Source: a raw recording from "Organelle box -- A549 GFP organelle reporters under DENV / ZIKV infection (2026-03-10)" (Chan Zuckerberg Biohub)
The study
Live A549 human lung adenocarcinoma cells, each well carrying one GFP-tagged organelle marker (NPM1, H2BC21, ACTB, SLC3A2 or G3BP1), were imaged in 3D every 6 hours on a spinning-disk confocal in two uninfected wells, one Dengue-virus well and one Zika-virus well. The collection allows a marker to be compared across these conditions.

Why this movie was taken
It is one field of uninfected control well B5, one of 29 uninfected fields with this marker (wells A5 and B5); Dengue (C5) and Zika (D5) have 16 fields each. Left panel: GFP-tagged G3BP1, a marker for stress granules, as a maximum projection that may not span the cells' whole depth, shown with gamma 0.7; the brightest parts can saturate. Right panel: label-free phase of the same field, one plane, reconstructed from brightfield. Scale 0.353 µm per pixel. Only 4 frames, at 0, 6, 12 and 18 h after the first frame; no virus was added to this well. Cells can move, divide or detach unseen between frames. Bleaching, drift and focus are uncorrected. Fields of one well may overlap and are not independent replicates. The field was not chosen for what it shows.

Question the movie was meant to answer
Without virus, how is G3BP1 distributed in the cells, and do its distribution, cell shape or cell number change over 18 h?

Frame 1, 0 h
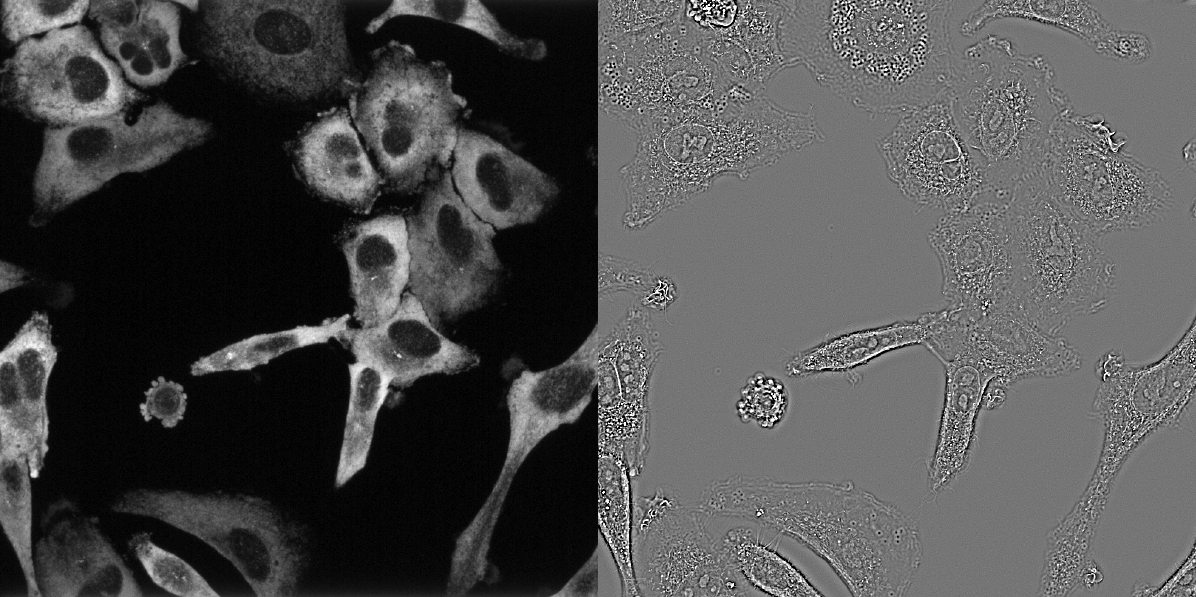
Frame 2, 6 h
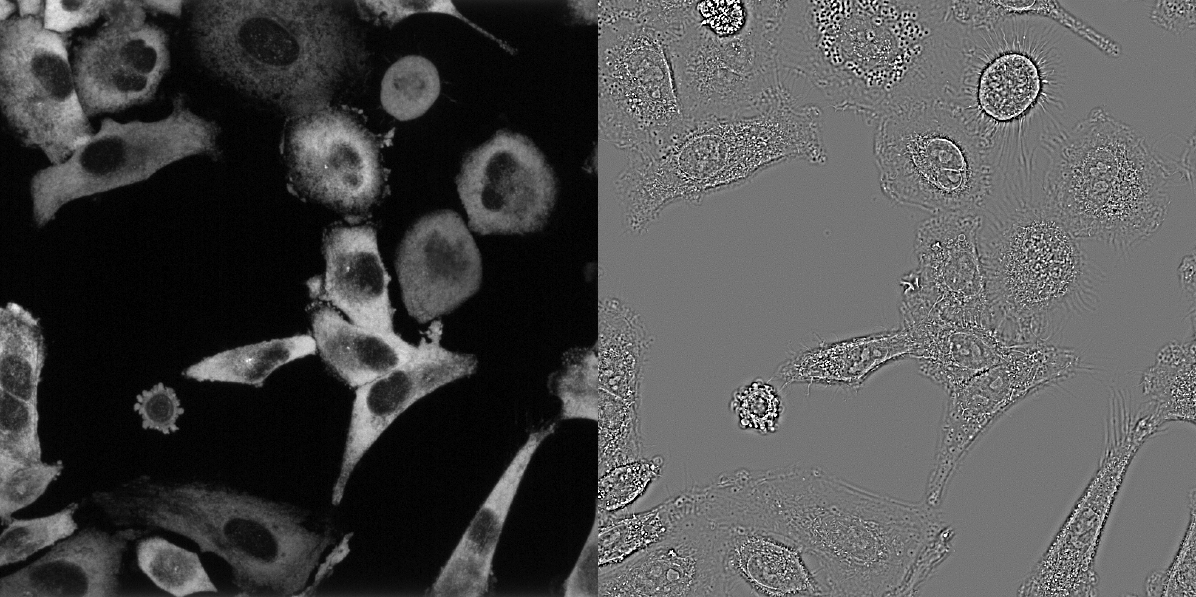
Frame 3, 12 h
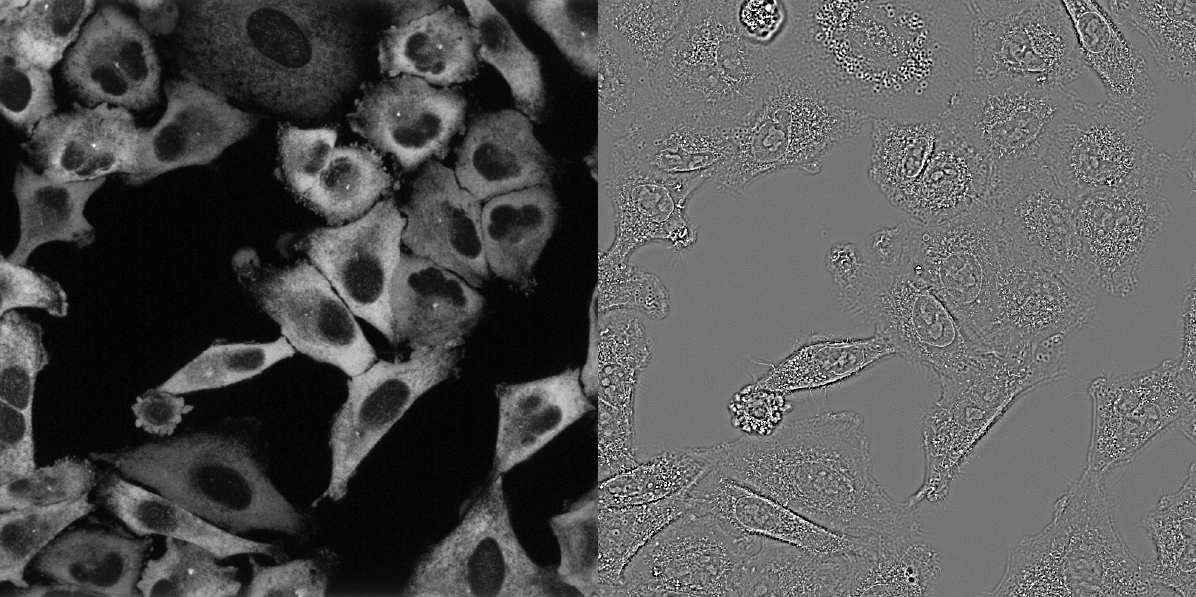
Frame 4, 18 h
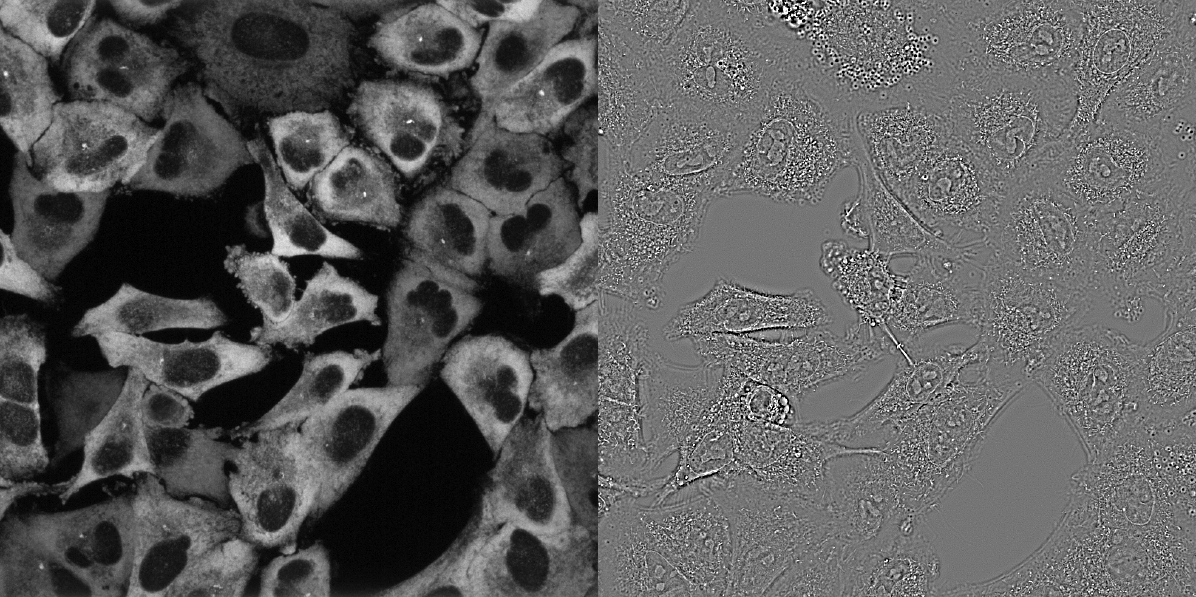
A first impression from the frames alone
A cell with a smooth oval nucleus appears to give one daughter with a simple nucleus and one with a multilobed nucleus. Frames show: an oval nuclear shadow at 0 h, an irregular, poorly bounded shadow as the cell draws in at 6 h, then at 12 h two similarly dim cells, one with a simple elongated nucleus and one with about three or four lobes. At 18 h the lobed nucleus is still lobed, apparently more so. Established: lagging chromosomes, multipolar spindles or incomplete post-mitotic nuclear fusion can produce lobed nuclei. Inference: the lobing probably arose during this division and reached the two sisters unequally. The parentage is inferred across 6 h gaps, and nuclei are seen only as absence of G3BP1.

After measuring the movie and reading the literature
Lobed nucleus in one likely daughter cell
After a cell probably divided, one of its two likely daughters had a lobed nucleus and the other a nearly simple one; this was clear by eye in 2 of 6 presumed divisions inspected, but lobed nuclei are common in these cancer cells and the cause could not be tested.

What cannot be tested comes first. The movie shows no chromosomes, envelope or spindle, no z-stack was available, and frames are 6 h apart. Neither the cause of the lobing nor the parentage can be proved.

The shapes themselves are there. A dim cell draws in by 6 h with retraction fibres and a blurred nuclear shadow, as a cell entering mitosis would. At 12 h two dim cells occupy its place. One nucleus is lobed (solidity 0.79) and the other is nearly simple (0.91), with areas of 173 and 147 square micrometres against 189 for the presumed mother. The lobed cell has the lowest solidity of 60 segmented uninfected nuclei, and the difference keeps its sign at all four thresholds tried. By 18 h it is less special: the gap shrinks at three of four thresholds, and 15.9% of random pairs differ as much, against 3.3% at 12 h. These percentages describe a case chosen for its look and are not significance tests.

Parts of the reader's account fail. The mother was dented, the simple sister is notched and partly veiled, and the lobed nucleus does not become more lobed by solidity. Four similarly dim cells, not two, are present at 12 h, because a bilobed neighbour seems to divide in the same interval. Position alone supports the pairing. Projection or overlying cytoplasm could exaggerate the outline; phase agrees with it by eye, but my phase statistic did not.

I inspected six presumed divisions in uninfected fields, chosen by eye and not exhaustively. Two look lobed/simple: this one and a dim pair in A5_6, whose 18 h gap is matched by 28.6% of random pairs. One is weakly unequal, two have both sisters lobed or scalloped, and one has both near-smooth. Lobed nuclei occur in all six movies viewed; between 6/52 and 20/82 uninfected nuclei per time point fall below 0.90.

I therefore favour ordinary variation in nuclear folding after division (inference, about 60%) over a mitotic error shared unequally (about 20%). Evidence that nuclei reshape between divisions is weak: the neighbour that looks newly bilobed at 18 h loses solidity at only two of four thresholds.

The record has no paper and does not discuss nuclear shape. The nearest paper I opened, PMC12157408, measures abnormal nuclear shape after mitosis with CTCF loss. YB-1 knockdown and CENP-E inhibition also give lobed or misshapen nuclei. What remains new is at most two anecdotal pairs of unequal sisters in untreated A549. Minute-scale DNA and lamin imaging would decide it.

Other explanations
(1) Segregation or envelope-reassembly error at this mitosis reaching the sisters unequally, about 20%. For: the unusual 12 h gap, B lobed at first sight, a second such pair in A5_6. Against: sister areas are similar, no micronucleus or bridge is seen. Needed test: minute-scale imaging of DNA and lamin; cannot be run here.
(2) Mispairing, about 12%: A or B comes from neighbour R (bilobed at 6 h, 0.876) or migrated in. For: overlapping brightness, 6 h gaps. Against: positions (A/B at M's site, C/D at R's). Needed test: continuous tracking; cannot be run.
(3) Projection or overlying cytoplasm makes the lobes, about 8%. For: it plainly veils A's edge, threshold changes solidity, no z-stack was available. Against: a lobed outline for B at two times and phase agreement by eye.

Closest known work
Nearest: PMC12157408 (opened, passages): daughter-nucleus circularity after anaphase; CTCF loss increases abnormal post-mitotic shape while interphase population shape is unchanged. Same: abnormal nuclear shape following mitosis. Differs: perturbation, and no sister-to-sister comparison in the passages read. PMC4350100 (opened, passages): YB-1 knockdown in HeLa gives lobulated nuclei through faulty envelope reassembly, with chromosome partitioning perhaps correct; induced. PMC8035210 (opened, passages): newborn RPE1 cells with misshapen or multiple nuclei after CENP-E inhibition; induced. PMC13761373 (opened, passages): mouse fibroblast nuclear blebs typically form within 12 h after mitosis; blebs are not lobes. PMC8534263 (abstract only): nuclear lobules with ZO-2 loss. PMC8491657 (abstract only): programmed unequal sister nuclei in fly. Left as new: at most, two anecdotal untreated A549 pairs with unequal lobing.

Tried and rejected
Brightness as lineage label: candidate daughters overlap. Automatic lobe counts: undercount visible lobes. Phase texture inside/outside: no discrimination. First solidity table: gaps between cells scored as nuclei; filtered in a check, which still misses, merges or splits nuclei. Infected counts in a check (DENV plus ZIKV 4/31, 12/35, 17/39, 18/36 below 0.90) look higher, but one field each, unblinded and imperfect contours: no claim. Polygon-Otsu areas for R at 0 h and A at 18 h included cytoplasm. Earlier claim that B5_10 partly repeats it: dropped, since the bright sisters' solidities are alike at all thresholds. A check gave no output and was rerun as a check. The A5_6 dim gap at 18 h (0.068) is matched by 28.6% of random pairs.

